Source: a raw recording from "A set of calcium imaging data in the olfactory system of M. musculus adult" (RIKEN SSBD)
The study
In vivo two-photon GCaMP imaging of the adult mouse olfactory system (sensory neurons, their axon terminals in glomeruli, mitral/tufted cells), comparing activity during nasal airflow and during odors at several dilutions.

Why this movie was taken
It is one trial of a series pairing guaiacol or acetophenone with periodic or continuous airflow; here guaiacol 1:1000 with periodic airflow, one artificial sniff per 0.6 s (odor, dilution and airflow inferred from file labels, the sniff period also from the series' signals). Cells are mitral/tufted, probably dendrites in glomeruli (inferred); GCaMP variant not recorded. Both panels show the same 509 x 24 µm strip. Top: fluorescence (gray). Bottom: dF/F against the mean of 47-52 s, blurred over 4 µm: black no change, red +30%, yellow +80%, white +150% or more, blue -25%, cyan -50%. 207 frames, 0.106 s apart, each the mean of 3 scans, cover 47.0-68.8 s of a 76 s recording. Stimulus times are not recorded; odor onset at about 54 s is inferred from other trials. Motion, bleaching and detector offset are uncorrected. Nobody chose this trial for what it shows; it may be uneventful.

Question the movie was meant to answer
Does mitral/tufted calcium change with periodic airflow and around the presumed odor time, and if so where and when?

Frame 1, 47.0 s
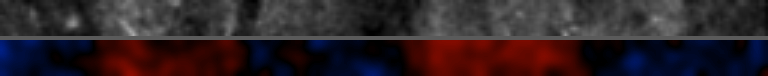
Mitral and tufted cells are the output neurons of the olfactory bulb. Each typically sends one apical dendrite into a single glomerulus, where its tuft receives glutamate from sensory axons that share one odorant receptor. Sister cells of a glomerulus therefore tend to be active together, while periglomerular and other interneurons inhibit them and their neighbors. In other work, airflow alone can drive this circuit [PMC3027679], probably because some sensory neurons respond to mechanical force as well as to odorants, so each sniff can pace mitral/tufted firing. GCaMP reports the resulting calcium, smoothed by the sensor's slow decay. This trial asks how guaiacol, presumably arriving near 54 s, changes activity already paced by artificial sniffs every 0.6 s.

Before the presumed odor, the tissue is already unevenly active. Two domains about 100 and 110 µm wide, the size of glomeruli, sit roughly 7-15% above their own 47-52 s average, while the tissue between and beside them is near or slightly below its average. The detector offset is not subtracted, so such percentages probably understate the calcium change. The dim gaps in the fluorescence probably separate neighboring glomerular neuropils. Such sharply bounded, coherent elevation suits shared sensory drive to sister dendrites, perhaps at one sniff phase, but a spontaneous burst is equally possible. Only repetition at 0.6 s would tie it to airflow.

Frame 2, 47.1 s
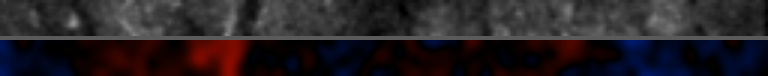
Calcium leaves the two glomerular domains unevenly within one 0.1 s frame, so not all their dendrites follow one drive at the same moment. In the wider one, the signal falls from about 12% above average to near zero across the whole 110 µm, leaving only faint patches. Its sister dendrites may have stopped firing together as sensory input lapsed, perhaps with help from periglomerular inhibition. That is quick for GCaMP, whose decay often takes longer, so a small shift of the tissue in depth could contribute.

The other domain dims over much of its width, from about 8% to 4%, but brightens from about 6% to 13% in a band about 37 µm wide at one edge, beside a bright process and a dark gap. This could be a subset of dendrites firing later, perhaps those of another glomerulus. The process and gap keep their place, which makes sideways movement across that border an unlikely cause. Whether either change follows the 0.6 s airflow cycle cannot be told from two frames.

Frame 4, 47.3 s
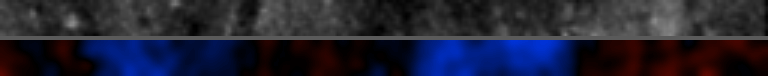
Both glomerular domains now fall together to a calcium trough, so the edge band looks like a follower of the same rhythm that lags by about a frame. At 47.2 s both are below average, except for that band. By 47.3 s the wider one is about 14% below across roughly 105 µm; the other is about 11% below over some 55 µm, and its edge band, the last to brighten, only about 5%. Because the baseline averages over ongoing activity, this need not mean inhibition; sister dendrites may only be between bouts of sensory input.

The tissue beyond the wider domain moves the opposite way, from about 3% below to 4% above average, as if another glomerulus fires at a later sniff phase. Peak to trough took about 0.3 s, half the airflow period, which fits pacing but shows no full cycle yet. The tissue between the domains barely changes, which argues against uniform movement, though pulsatile tissue motion could still contribute to so fast a fall.

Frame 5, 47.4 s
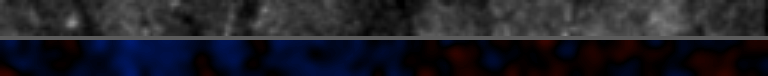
The wider glomerular domain regains its calcium almost at once, climbing from about 14% below its average to near zero across roughly 105 µm within one frame. Its sister dendrites were probably re-excited together by a new volley of sensory input, which GCaMP can report this quickly because it rises faster than it decays. The other domain is only partly recovered, still about 6% below average over most of its width and 3% below in its edge band. Its slower recovery supports a lag behind the wider domain, as if its sensory input arrives at a later sniff phase.

The tissue between the domains, nearly steady until now, slips to about 3% below average, while the tissue beyond the wider domain loses most of its slight elevation. Lateral inhibition could do this, but so could separate timing in other glomeruli. A trough reversing about 0.3 s after the first peak fits 0.6 s pacing, though rhythmic tissue movement remains possible; a peak near 47.6 s would strengthen the case for a rhythm.

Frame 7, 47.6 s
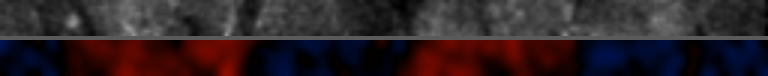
Both glomerular domains complete a first cycle: their sister dendrites probably receive the next sniff's volley of sensory input and fire again, one domain slightly ahead of the other. The wider domain jumps from near its average to about 14% above at 47.5 s, strongest at about 21% in a band some 40 µm wide, then eases to roughly 9% by 47.6 s. The other reaches only about 4% at 47.5 s but 9-12% at 47.6 s. Both occupy nearly the same extents as at 47.0 s, so the peaks return after 0.5-0.6 s, as predicted for 0.6 s pacing, and the lag holds through fall and rise.

Tissue between the domains stays slightly below average, while tissue beyond the wider domain drops to about 3-4% below, out of step with it. Different receptor input or lateral inhibition could explain this. A slanted process also appears in the lagging domain, so rhythmic movement in depth remains possible; one cycle cannot exclude it.

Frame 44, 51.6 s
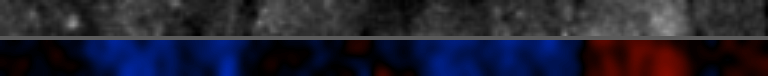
The two glomerular domains have followed a 0.60 s rhythm for four more seconds, so sensory drive to their sister dendrites repeats with little adaptation. The wider domain peaks at 12-15% every cycle: it goes from about 14% below average at 50.9 s to 13% above at 51.1 s and back to a trough by 51.4 s. The other domain still lags, by only about 0.03 s over most of its width but 0.08 s in its edge band. So regular a repetition rules out a single spontaneous burst, and when the same tissue received steady airflow in another trial the rhythm was absent, so the airflow pulses are its likely source.

The surrounding tissue, including a third, sharply bounded domain about 62 µm wide beyond the wider one, runs weakly in the opposite phase, by about 3-5%. The third domain rises further at 51.4-51.6 s, to about 9%. It may be a glomerulus driven at a later sniff phase, or one released from lateral inhibition. A bright spot beside the lagging domain stays in place, which argues against large sideways movement, but rhythmic depth shifts remain possible.

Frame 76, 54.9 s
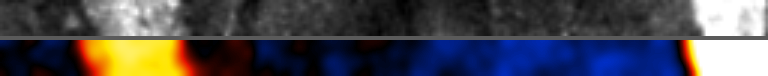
Guaiacol has probably arrived: mitral/tufted dendrites in a subset of glomeruli now respond far beyond the airflow rhythm, as if receptors tuned to it drive strong glutamate release. After an ordinary trough at 54.4 s, calcium at 54.5 s jumps to 50-65% in about 65 µm of the lagging domain and 30-70% in the wider one. A domain at the field's edge, only weakly rhythmic before, follows at 54.6 s and reaches the 150% display limit from 54.7 s. The first odor peak comes about 0.45 s after the last airflow peak rather than 0.6 s, as if stronger drive fires the dendrites sooner. Neighboring bright structures hold still, so movement cannot explain this.

The wider domain falls about 11% below average by 54.9 s, resembling one enlarged sniff response, whereas the edge domain stays high and the 65 µm patch passes 110% and declines only to about 80%. The lagging domain's remaining 40 µm rises only about 25% and fades, so I probably merged two glomeruli earlier.

The third domain, previously high during the wider one's trough, now sits about 12-14% low, and tissue between the domains also dips. Lateral inhibition is likely, though lost excitation is possible.

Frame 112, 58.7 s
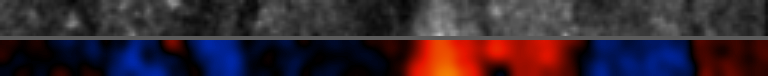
Guaiacol now drives different glomeruli along different courses: one keeps answering every sniff at full strength while others adapt. The wider domain fires a large pulse every 0.6 s from 55.3 s, averaging 63% at first and then 66-74% through 58.3 s, with no decline. About 48 µm of it peaks near 90-105% and the adjoining 60 µm at 45-50%, against 12-15% before, and calcium falls to near average within 0.3-0.4 s each time. The unequal peaks, split at a seam, suggest that I may have merged two glomeruli here too.

The 65 µm patch shrinks sniff by sniff instead, from about 115% at 55.3 s to 63% at 57.1 s and 29% at 58.2 s, and its troughs sink to 14% below average. The edge domain leaves its saturated response after 55.3 s and swings between about 0 and 18% from 57 s. Since the wider domain still responds in full, odor is probably still present, so the fading reflects adapting sensory neurons or growing inhibition. Mixed adapting and sustained responses already occur in the glutamate input to these dendrites in other mice [PMC8059884].

The third domain stays about 3-12% low and the 40 µm beside the patch swings from near average to 14% below, which suits lasting inhibition or lost excitation. Bright spots hold position, so movement is unlikely to explain these differences.

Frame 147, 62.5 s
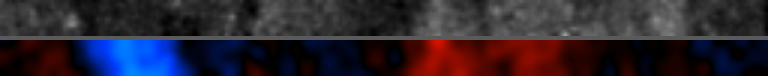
The odor drive ends abruptly, and the glomeruli that answered it are left depressed for very different times. The wider domain's pulses stay at 66-73% on average until 60.1 s, then stop within one sniff: near 60.7 s it shows no real peak, at 61.3 s only about 10%, and from 61.9 s it again swings from about 15% above average to 13% below, as before odor. The third domain returns from about 10% low to near average at 60.4-60.6 s. So many domains changing together suggests that guaiacol left the nose.

The 65 µm patch, one of the strongest responders, goes from a last 13% pulse at 60.1 s into deep suppression and loses its sniff pacing. Its calcium stays about 26-28% below average, nearly 40% in its core, with a ripple of only about 1%, well below its pre-odor troughs of about 11%. Adapted sensory neurons, or presynaptic inhibition of their terminals, could remove both tonic and airflow-driven input; direct inhibition of the dendrites is possible, though in other work suppressed mitral/tufted responses usually come with reduced glutamate input [PMC8059884]. A bright spot beside the patch holds its place and other domains keep cycling, and the suppression recurs in a repeat trial, so bleaching, movement or focus change is unlikely.

The edge domain sits up to 10% below average, a much weaker after-effect than the patch's.

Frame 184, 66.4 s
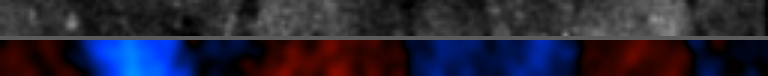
Most glomeruli have returned to sniff-paced activity, but the 65 µm patch that responded strongly to guaiacol has not. Its dendrites stay about 21-30% below average, deeper in the core, with almost no rhythm until about 65 s and then a shallow rise to 21% below at 66.0-66.2 s, so its pacing is only faintly back. Persistent suppression confined to a strong responder fits sensory adaptation, presynaptic inhibition or a slow intrinsic after-effect in the dendrites. A nearby bright spot stays put, which argues against a focus change.

The adjoining 40 µm, mostly below average through the cycle since the odor, again swings from about 11% below average to 11% above, peaking at 66.2 s. This different recovery strengthens the case that it is a separate glomerulus. The wider domain cycles from about 13% below average to 15-18% above, and its border band peaks slightly higher than before odor, near 21%. The third domain again rises 5-11% in its trough.

Tissue between the domains, which before odor rose only about 3-5% out of step with the wider domain, now reaches 8-11% on some cycles. It may have gained late-phase sensory input or lost inhibition; rhythmic depth movement could contribute.

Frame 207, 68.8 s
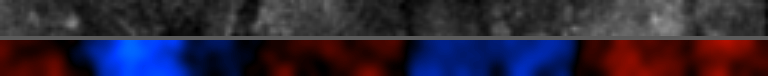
The 65 µm guaiacol-responsive patch is still suppressed about 14 s after its response began, but its sniff pacing is coming back. Its peaks climb from about 21% below average at 66.7 s to 14-15% below at 67.9-68.6 s, while its troughs stay at 23-28% below, so each sniff now moves it by roughly half its pre-odor swing. Sensory input or dendritic excitability is probably recovering before the tonic activity does. A thin slanted process there brightens in the same phase, as does the adjoining 40 µm, which peaks at about 11% at 67.9 s and 7% at 68.5 s. Both could be dendrites sharing the sniff volley.

The wider domain runs an ordinary cycle, climbing from about 13% below average near 68.3 s to 18% above at 68.5 s, strongest in its 40 µm border band at about 23%, and falling back to 12% below by 68.8 s. Its sister dendrites thus still receive strong airflow-driven input.

The third domain and the edge domain beyond it instead rise to about 11-12% in the wider domain's trough, probably from later-phase input. The tissue between the domains keeps its out-of-step rhythm, but at roughly 5%, so its apparent gain at 66 s was not fully sustained.

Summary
Mitral/tufted dendrites of one glomerulus share sensory input, so their calcium rises together. From 47.0 s, discrete domains here cycled every 0.60 s, as expected if airflow drove their sensory neurons. The wider domain usually swung from about 14% above its average to 14% below (detector offset not subtracted, so probably understated). The region beside it lagged by 0.03-0.08 s, and the third domain and other surrounding tissue ran nearly opposite by 3-5%.

At about 54.5 s, presumed guaiacol drove a subset far harder: a 65 µm patch passed 110% and an edge domain 150%. The patch's peaks then shrank sniff by sniff, from about 115% to 13% at 60.1 s, and the edge domain faded within about 2 s, while the wider domain pulsed at 63-74% on every sniff from 55.3 to 60.1 s. Odor drive probably ended just after that: the wider domain missed a sniff and regained its ordinary rhythm by 61.9 s, and the patch dropped to about 28% below average without pacing. The patch was still low at 68.8 s, but its sniff rhythm had returned to roughly half size.

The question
Yes, calcium changes with periodic airflow and around the presumed odor time. The airflow rhythm is seen in all twelve cycles before 54.4 s; in a trial of the same field with steady airflow it was below 1% before odor. The odor response begins at 54.5 s in the patch and wider domain and 54.6 s in the edge domain, with small dips in the third domain and the tissue between. A repeat trial gave the same pattern, including the missed sniff and the suppressed patch, and acetophenone 1:100 instead suppressed the wider domain after at most a brief response. Bulk movement is unlikely: lateral shifts were about 0.1 µm or less, and the patch lay almost flat while neighbors cycled. Stimulus times are not recorded, and no odor-free trial was compared. In the steady-airflow trial the response itself pulsed at about 0.6 s, so the large pulses may follow odor delivery as well as sniffing.

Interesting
1. The patch loses its sniff pacing just when the odor probably ends, while other domains soon regain theirs. Adapted sensory neurons may have lost mechanical as well as odor responses; presynaptic inhibition or a dendritic after-effect could also explain it. In other work, suppressed mitral/tufted calcium usually accompanies reduced glutamate input [PMC8059884], which favors lost input. The same suppression after odor in steady airflow shows that tonic activity falls too. Imaging sensory terminals, with and without GABA-B blockade, would test this.

2. The third domain peaks near the wider domain's trough. Later-phase input fits better than inhibition coming from the wider domain: this opposed rhythm did not grow when the wider domain's pulses did, and in an acetophenone trial it continued after the wider domain had stopped cycling. Its steady 3-12% dip during odor could still be lateral inhibition. Changing sniff period, or silencing periglomerular cells, would separate them.

3. The wider domain's pulses hold steady while the patch's response shrinks. I am sure of the contrast, measured on every sniff and repeated in another trial. Less adaptation, or release from inhibition, could let some glomeruli sustain their output as others fade. Repeated trials at several dilutions, with terminals and dendrites imaged together, would test it.

